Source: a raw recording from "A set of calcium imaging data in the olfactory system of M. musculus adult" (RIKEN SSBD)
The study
Two-photon GCaMP imaging in living adult mice, of olfactory sensory neurons or of mitral/tufted cell dendrites in olfactory bulb glomeruli, under controlled nasal airflow. Across the collection, airflow rate, odor, dilution and periodic versus continuous airflow are varied.

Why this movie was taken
It is one trial of many, not selected for its content. It films the olfactory bulb, mitral/tufted cells (dendrites in glomeruli, inferred). The odor is benzaldehyde 1:100, with one artificial sniff per 0.6 s; both are inferred from labels. The "Val" in the file name is unexplained. The GCaMP variant is not recorded. Both panels show the same 509 x 24 µm strip. Top: fluorescence in gray, lightly smoothed. Bottom: dF/F against the mean of 47-52 s, blurred by 4 µm; black no change, red +30%, yellow +80%, white +150% or more, blue -25%, cyan -50%. The 207 frames, 0.106 s apart, each average 3 scans and cover 47.0-68.8 s of a 76 s recording. Stimulus times are not recorded; onset near 54 s is inferred from sampled trials of the series, and no offset is given. Motion and bleaching are uncorrected, and detector offset is not subtracted.

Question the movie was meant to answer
Does fluorescence in this strip change around odor presentation and with the sniff cycle, and if so where, when and in which direction?

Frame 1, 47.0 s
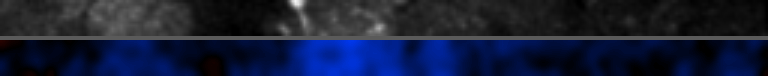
The mouse olfactory bulb is resting before odor, with calcium in its mitral/tufted dendrites fluctuating rather than flat. Each glomerulus gathers axons of sensory neurons that express one receptor type. These axons release glutamate onto the apical tufts of mitral and tufted cells, while periglomerular and short-axon cells shape the response by inhibition. Calcium enters the tufts through voltage-gated channels and NMDA receptors, so GCaMP reports depolarization and spiking, smoothed by the sensor's slow decay. Sensory neurons can also respond to airflow itself: in earlier work about half of glomeruli received airflow-driven sensory input, and mitral dendrites responded to airflow in about 80% (reviewed in PMC13116878). Sniffs may therefore pace a glomerulus without odor. The trial asks whether benzaldehyde, carried on artificial sniffs every 0.6 s, excites or suppresses particular glomeruli, and whether they follow the sniff.

A rounded, evenly labelled neuropil about 70 µm across is probably one glomerulus. Beyond a dim gap, a second holds a very bright process and bright puncta, likely a thick dendrite and its tuft branches; fainter neuropil fills the rest. The second territory lies roughly 20% below its own 47-52 s mean, and the first slightly under 10% below. The second glomerulus is therefore probably in a trough of ongoing activity, perhaps between sniff-driven or spontaneous bursts, though a small focal shift could also lower its signal.

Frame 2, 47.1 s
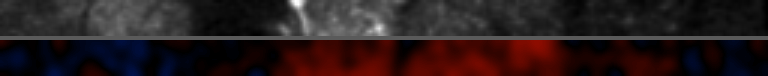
The second glomerulus and the neuropil on its far side depolarize together within about 0.1 s, climbing out of their trough. The second territory goes from roughly 20% below its mean to about 10% above it, and the neuropil beyond it rises from nearly 10% below to about 10% above. The first glomerulus climbs only about 5 points and stays slightly below its own mean, so the excitation is much stronger in some territories than in others.

A rise this fast fits a near-synchronous burst in many tuft branches, with calcium entering through voltage-gated channels as sensory axons release glutamate; in other work, sister mitral and tufted dendrites often fire together within a glomerulus. It precedes the inferred odor onset, so airflow-sensitive sensory input on one artificial sniff is a plausible drive, but only repetition every 0.6 s would separate that from spontaneous bursting. The bright dendrite and puncta hold their positions, making lateral movement a weak explanation, though a brief focal shift remains possible.

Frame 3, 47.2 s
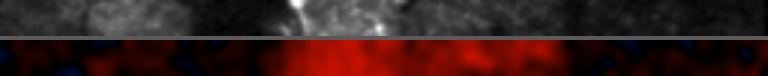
The mitral/tufted tufts of the second glomerulus and the neuropil beyond it are still loading calcium, but more slowly. The second glomerulus climbs from about 10% to just over 20% above its mean, after a jump of nearly 30 points in the previous step, and the neuropil beyond reaches about 15%. The near-baseline seam between them has filled in, so two adjoining territories, together about 200 µm long, are now active at once.

The slowing suggests that the strongest calcium entry is over. Late spikes and GCaMP's own rise time probably carry the signal upward, while periglomerular inhibition may already be limiting further firing. The active zone ends sharply at the dim gap and at its far edge, as expected if input is confined to particular glomeruli. The first glomerulus moves from slightly below to a few percent above its mean, a small rise in the same direction that may be weak drive from the same source. Whether this is sniff-driven remains open until it repeats.

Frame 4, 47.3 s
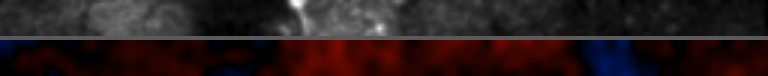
The active territories have passed their calcium peak, and their mitral/tufted tufts are now clearing calcium faster than they take it in. The second glomerulus falls from just over 20% to about 10% above its mean, and the neuropil beyond it from about 15% to 6%, so the faint seam between them begins to reappear. The whole rise and turnover has taken about 0.3 s, short enough to fit within one 0.6 s sniff.

Firing has probably stopped or slowed sharply as sensory input wanes and periglomerular inhibition acts, leaving pumps and exchangers to remove calcium. Losing about half the signal in 0.1 s is quick for many GCaMPs, so a small focal shift may contribute. The first glomerulus holds about 4% above its mean, having risen some 12 points over the same 0.3 s. It has not yet turned down, so it may be following the same cycle weakly and slightly later.

Just past the far edge, a patch about 30 µm wide dips roughly 10% below its mean. Local inhibition is possible, but this neuropil is dim and one frame could be noise.

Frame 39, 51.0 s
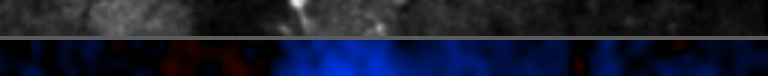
The second glomerulus and its neighboring neuropil keep a regular rhythm before the inferred odor onset, with no lasting rise or suppression. Since the first burst the second has peaked six more times, at a steady 0.60 s period, swinging from about 25% below its mean to just over 20% above. The latest peak is at 50.8 s, and the glomerulus now lies about 16% below and is still falling. The adjoining neuropil moves in step with smaller amplitude. The period matches the artificial sniff, so airflow-driven sensory input is probably pacing these tufts, although no sniff trace confirms it.

If neural, mitral/tufted tufts are firing in a burst on each sniff, with inhibition and calcium extrusion closing each one. Losing nearly 40 points in about 0.2 s is fast for many GCaMPs, so sniff-linked axial movement remains a rival, even with the dendrite laterally fixed. The first glomerulus follows the same period with about a third of the amplitude, peaking about 0.05 s later, so a uniform illumination change is unlikely. The dip past the active band did not last and was probably noise.

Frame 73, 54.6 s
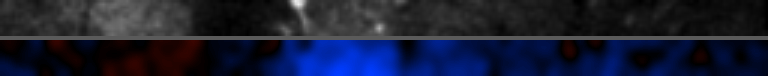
Benzaldehyde has not yet visibly changed this strip: about 0.6 s past the inferred onset, the second glomerulus and the neuropil beyond it still run the pre-odor cycle. The second peaks about 17% above its mean at 54.4 s, crosses baseline a frame later and now lies about 20% below. Odor may not have reached the receptors, or these tufts may be insensitive to it.

The cycle has kept its 0.60 s period without drifting, six cycles in every 3.6 s, with rise and fall each taking about half of it. Such regularity favors external pacing by the artificial sniff over spontaneous bursting. Because sniffs can also move tissue, the timing alone does not exclude movement through focus.

The first glomerulus is near its mean while the second falls. Its cycle is smaller and slightly delayed, which explains the offset without lateral inhibition.

The dim gap between these two glomeruli has also fired once on its own: at 53.2 s it jumped to about 20% above its mean within 0.1 s, with sharp edges, and decayed in about 0.3 s. It is therefore probably a weakly labelled glomerulus with occasional spontaneous bursts, since the surrounding cycles did not change.

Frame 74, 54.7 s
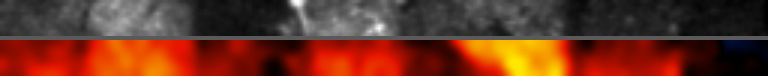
Benzaldehyde is probably now exciting mitral/tufted tufts in several glomeruli at once, about 0.7 s after the inferred onset. Within 0.1 s the first glomerulus, which had cycled by less than 10% either way, rises from about its mean to roughly 45% above. A patch about 75 µm wide beyond the second glomerulus goes from below its mean to roughly 60-75% above. Its sharp edges suggest a third glomerulus, separate from the second.

Such a synchronized rise fits odor-driven sensory axons releasing glutamate onto many tufts during one sniff, with spikes spreading calcium through sister dendrites. The second glomerulus reaches about 30%, only modestly above its usual sniff peaks. But it climbs 50 points in this one step, when its fastest pre-odor step was under 40 and it usually needs 0.2 s or more to reach its peak. Odor drive has therefore probably been added to its sniff cycle.

Movement could add to the rise, but the dendrite stays in place, the dim gap brightens much less and the far end barely changes. Persistence or repetition would strengthen the odor reading.

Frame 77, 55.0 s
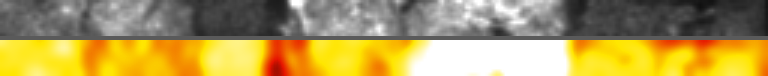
Benzaldehyde is now very probably driving mitral/tufted tufts across almost the whole strip. The third glomerulus leads, passing 150% above its mean by 54.8 s and filling about 105 µm up to its seam with the second; the display saturates there, and the unsaturated fluorescence suggests rises above 200%. The second reaches roughly 80%, well beyond its pre-odor peaks, so odor drive now adds to its sniff cycle. The first climbs to about 70% and then levels off.

The dim gap also reaches about 100%, with sharp edges, so much of it is probably a weakly labelled glomerulus, though out-of-focus neuropil may contribute. The distal neuropil does not respond as one unit. Its nearer part reaches about 80% by 54.9 s, whereas its outermost 40 µm lags by about 0.2 s, reaching 70-80% only by 55.0 s. Differing receptor sensitivity, giving different input latencies, could explain this order.

Such broad recruitment fits a strong odor dose, with glutamate release outpacing inhibition. The stationary dendrite and sustained rise make movement a poor main explanation. A narrow zone beside the dendrite responds least, perhaps because few tufts lie there.

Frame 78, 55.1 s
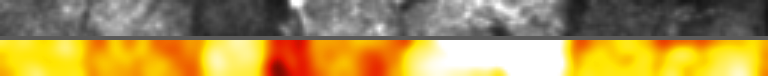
The odor response is now dipping in some mitral/tufted tufts while others stay loaded with calcium, so the glomeruli are no longer moving together. The second glomerulus drops from roughly 80% to just under 60% above its mean, and the tissue around its dendrite falls to about 30-35%. The third also dims, most clearly toward their shared seam and along one side; most of it stays above 150%, and the unsaturated fluorescence suggests a fall from about 220% to 180%. The first slips only slightly, the dim territory holds near 110%, and the outermost neuropil is still rising, to about 90%.

The second began to fall about 0.2 s after its peak at 54.9 s, when the pre-odor sniff cycle would also be falling. Firing there and in the third has therefore probably slackened as sensory drive from one inhalation wanes and periglomerular inhibition builds, a sniff cycle riding on a raised odor baseline. The slower territories may still be receiving input. The third glomerulus's branches dim together without obvious lateral displacement, but an axial shift could exaggerate the drop. A rebound about 0.6 s after the last peak would indicate sniff locking.

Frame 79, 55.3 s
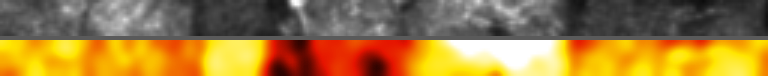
The second and third glomeruli are falling toward the trough of a sniff cycle while their neighbors stay loaded, so a fast rhythm is now superimposed on the odor response. Over about 0.1 s, the second falls from nearly 60% to about 30% above its mean, losing half its signal. The zone beside the dendrite and a small patch toward the third glomerulus approach baseline. The third loses even more in absolute terms, about 60 points by the unsaturated fluorescence: its saturated core shrinks, and the half nearer the second drops below 100%. The outer neuropil and the two parts of the distal neuropil lose about 10 points each, the dim territory stays near 100%, and the first barely changes.

The timing matches the pre-odor cycle, in which troughs follow peaks by about 0.3 s, so this drop need not mean that the odor response is ending. Firing has probably become too sparse between inhalations to offset calcium extrusion, through weaker sensory drive, local inhibition or both. The dim territory may receive longer-lasting input or clear calcium more slowly. Its steadiness beside such falls argues against a uniform focal shift, although tilted movement could still contribute. Renewed loading within about 0.3 s would support sniff pacing.

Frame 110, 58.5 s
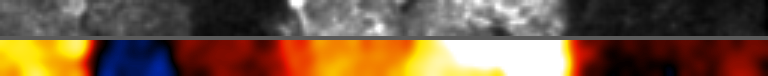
Benzaldehyde's broad excitation has resolved into glomerulus-specific states: sniff-locked and sustained, transient and, in one case, suppressed. The second and third glomeruli have peaked every 0.60 s since odor arrived. The second swings between about 5% and 65%, a somewhat larger cycle than before odor on a raised baseline, and is now near a peak. The third still has a core above 150%. A separate neuropil about 55 µm long on the outer side of the first holds near 70-80% and follows the same rhythm. The outermost neuropil also cycles, but now peaks about 0.15 s after the second.

The dim territory lost most of its rise within about a second and now sits near 10%, with the nearer distal neuropil similar. The first glomerulus has declined smoothly from about 65% above its mean, crossed baseline near 57.7 s and now lies just under 10% below, having almost lost its own sniff cycle.

Continuing odor sniffs probably maintain the active tufts. In the first glomerulus, periglomerular or short-axon-cell inhibition could be cutting tonic and sniff-driven firing; depressed sensory release, receptor adaptation or after-hyperpolarization could also contribute. Its sharp border with excited neuropil argues against bleaching or uniform movement. The divergent rhythms make one shared tissue movement an unlikely main cause.

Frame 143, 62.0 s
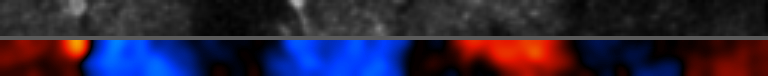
The benzaldehyde excitation has ended within about a second across the strip, leaving suppression of mitral/tufted tufts in the first two glomeruli. The second made its last odor-sized peak at 60.4 s, the tenth since odor arrived. It then fell without a visible peak at the next 0.6 s step, reached 34% below its mean by 61.3 s, and resumed small cycles at 61.6 s. The third has fallen from above 150% to roughly 15-40% over its mean, and the outer neuropil from 70-80% to about 10%. The first deepens smoothly to about 26% below, with almost no rhythm.

So abrupt and shared an ending suggests odor offset more than receptor adaptation, which need not stop all glomeruli together. Inhibition from periglomerular or short-axon cells, or after-hyperpolarization, could then hold firing below its tonic rate. The far end stays slightly raised, so bleaching alone cannot explain this.

A rounded structure about 15 µm wide, at the outer neuropil's border with the first glomerulus, remains 50-60% up, perhaps a tufted cell body clearing calcium slowly.

The second's swing is now only about 27 points, and the third peaks at its troughs, though the two moved in step before and during odor. This shift in relative phase is hard to get from uniform focal movement, although tilted motion remains possible.

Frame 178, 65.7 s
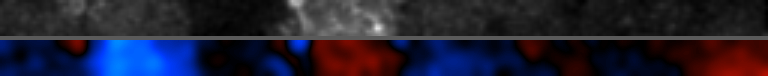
Mitral/tufted tufts in the second glomerulus are regaining their pre-odor rhythm, while the first stays suppressed. The second now climbs from about 23% below its mean to just over 10% above within 0.2 s. Its swing has grown step by step from about 27 points to 37, still at the 0.6 s sniff period. Inhibition or after-hyperpolarization there has probably eased, letting sniff-driven input trigger larger bursts again. A fixed focal oscillation would not readily shrink and regrow like this, so real firing looks likelier. The bright dendrite shows the same rhythm but stays lower, perhaps because focus has drifted slightly there.

The first glomerulus holds near 28% below its mean, with its sniff cycle essentially abolished. Continuing inhibition or lost tonic drive could explain this, though slow focal drift may deepen it.

The dim territory alone fired a burst at 63.0 s, reaching about 33% within 0.2 s and decaying in 0.3 s, much as it did before odor. Its tufts are therefore still excitable beside two suppressed glomeruli.

The odor-excited territories have largely cleared their calcium: the third glomerulus and the outer neuropil are near or slightly below baseline. The putative tufted cell body retains about 15%, having cleared about half as fast as the neuropil beside it. The outermost neuropil remains about 15% up.

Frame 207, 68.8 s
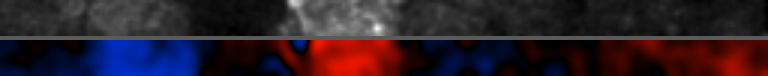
The mitral/tufted tufts of the second glomerulus have nearly regained their pre-odor rhythm, and those of the first are cycling again but in opposite phase. Within 0.3 s the second climbs from about 20% below its mean to just over 20% above, close to its 47-point swing before odor. The first does the reverse, falling from 10% above its mean at 68.5 s to about 16% below. Its swing has grown from almost nothing at 65.7 s to about 30 points, roughly twice its pre-odor size.

Both keep the 0.6 s sniff period, but the first now peaks about 0.25 s before the second, whereas before odor it peaked 0.05 s after it. Sniff-driven input has probably returned to the first as inhibition lifted, with a new balance of excitation and inhibition setting when it fires. In other work, tufted and mitral cells lock to different sniff phases without odor (PMC7378796), so a change in which cells dominate the signal is another possibility. The first's fine texture looks the same in its bright and dim phases, which makes axial movement less likely, though a slow focal drift cannot be excluded.

The third glomerulus and outer neuropil stay near baseline and the putative cell body has cleared its calcium, leaving mainly the outermost neuropil about 15% up.

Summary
Mitral/tufted dendrites take glutamate from receptor-specific sensory axons and are shaped by local inhibition; GCaMP reports their calcium. Before odor, the second glomerulus swung between about 25% below and 22% above its mean every 0.60 s, with weaker cycles elsewhere, including the first. From 54.7 s, benzaldehyde probably excited almost the whole strip within about 0.4 s: the third glomerulus passed 150% and the outermost neuropil lagged. Responses then diverged. The second, third and outer neuropil stayed excited and sniff-modulated for ten cycles, the dim territory and nearer distal neuropil fell back within about a second, and the first declined through baseline near 57.7 s to about 20% below by 60.5 s. Excitation collapsed from about 60.6 s across the strip, which suggests odor offset more than adaptation. The second then fell to 34% below its mean with a halved rhythm that nearly recovered by 68.8 s. The first stayed near 28% below and almost rhythmless until about 66 s, then resumed cycling in opposite phase to the second. The dim territory fired isolated bursts at 53.2 and 63.0 s.

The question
Largely answered. Odor-timed change is clear: broad increases at 54.7-55.1 s, mixed states by 58.5 s and decreases in the first two glomeruli at 62.0 s. Modulation at the sniff period is also clear: a 0.60 s cycle explains about 96% of the second glomerulus's pre-odor variance and persists through odor and recovery. Locking to the sniff itself is probable, not proven, because there is no sniff trace and the 0.6 s figure was inferred partly from signals in this series. Changing amplitudes and relative phases make one shared tissue movement an unlikely main cause, but axial movement was not measured and one trial cannot show reliability.

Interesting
1. The first glomerulus went from about 70% above its mean to 28% below while other glomeruli stayed excited for much of that decline. Inhibition may overtake its input, although habituation in other work was largely peripheral (PMC4585128). Suppression is fairly secure, its mechanism is not. Imaging sensory axons together with tufts, or blocking GABA receptors locally, would separate inhibition from lost input.

2. Odor changed sniff timing as well as strength. The first glomerulus peaked 0.05 s after the second before odor, lost its cycle, then returned peaking about 0.25 s before it; the third moved nearly into antiphase just after odor. Shifts in the balance of excitation and inhibition could explain this. The phase change is well supported here, its cause speculative. Stopping or changing artificial sniffs, with a recorded sniff trace and a calcium-insensitive reference fluorophore, would test it.

3. Excitation lasted about 6 s in the outer neuropil, but the dim territory, on the other side of the first glomerulus, fell from about 110% to 25% within 0.7 s. Receptor affinity, adaptation or inhibition may set response duration. The difference is well supported, its cause speculative. Repeated trials across dilutions and odor durations, with sensory-axon imaging, would help.

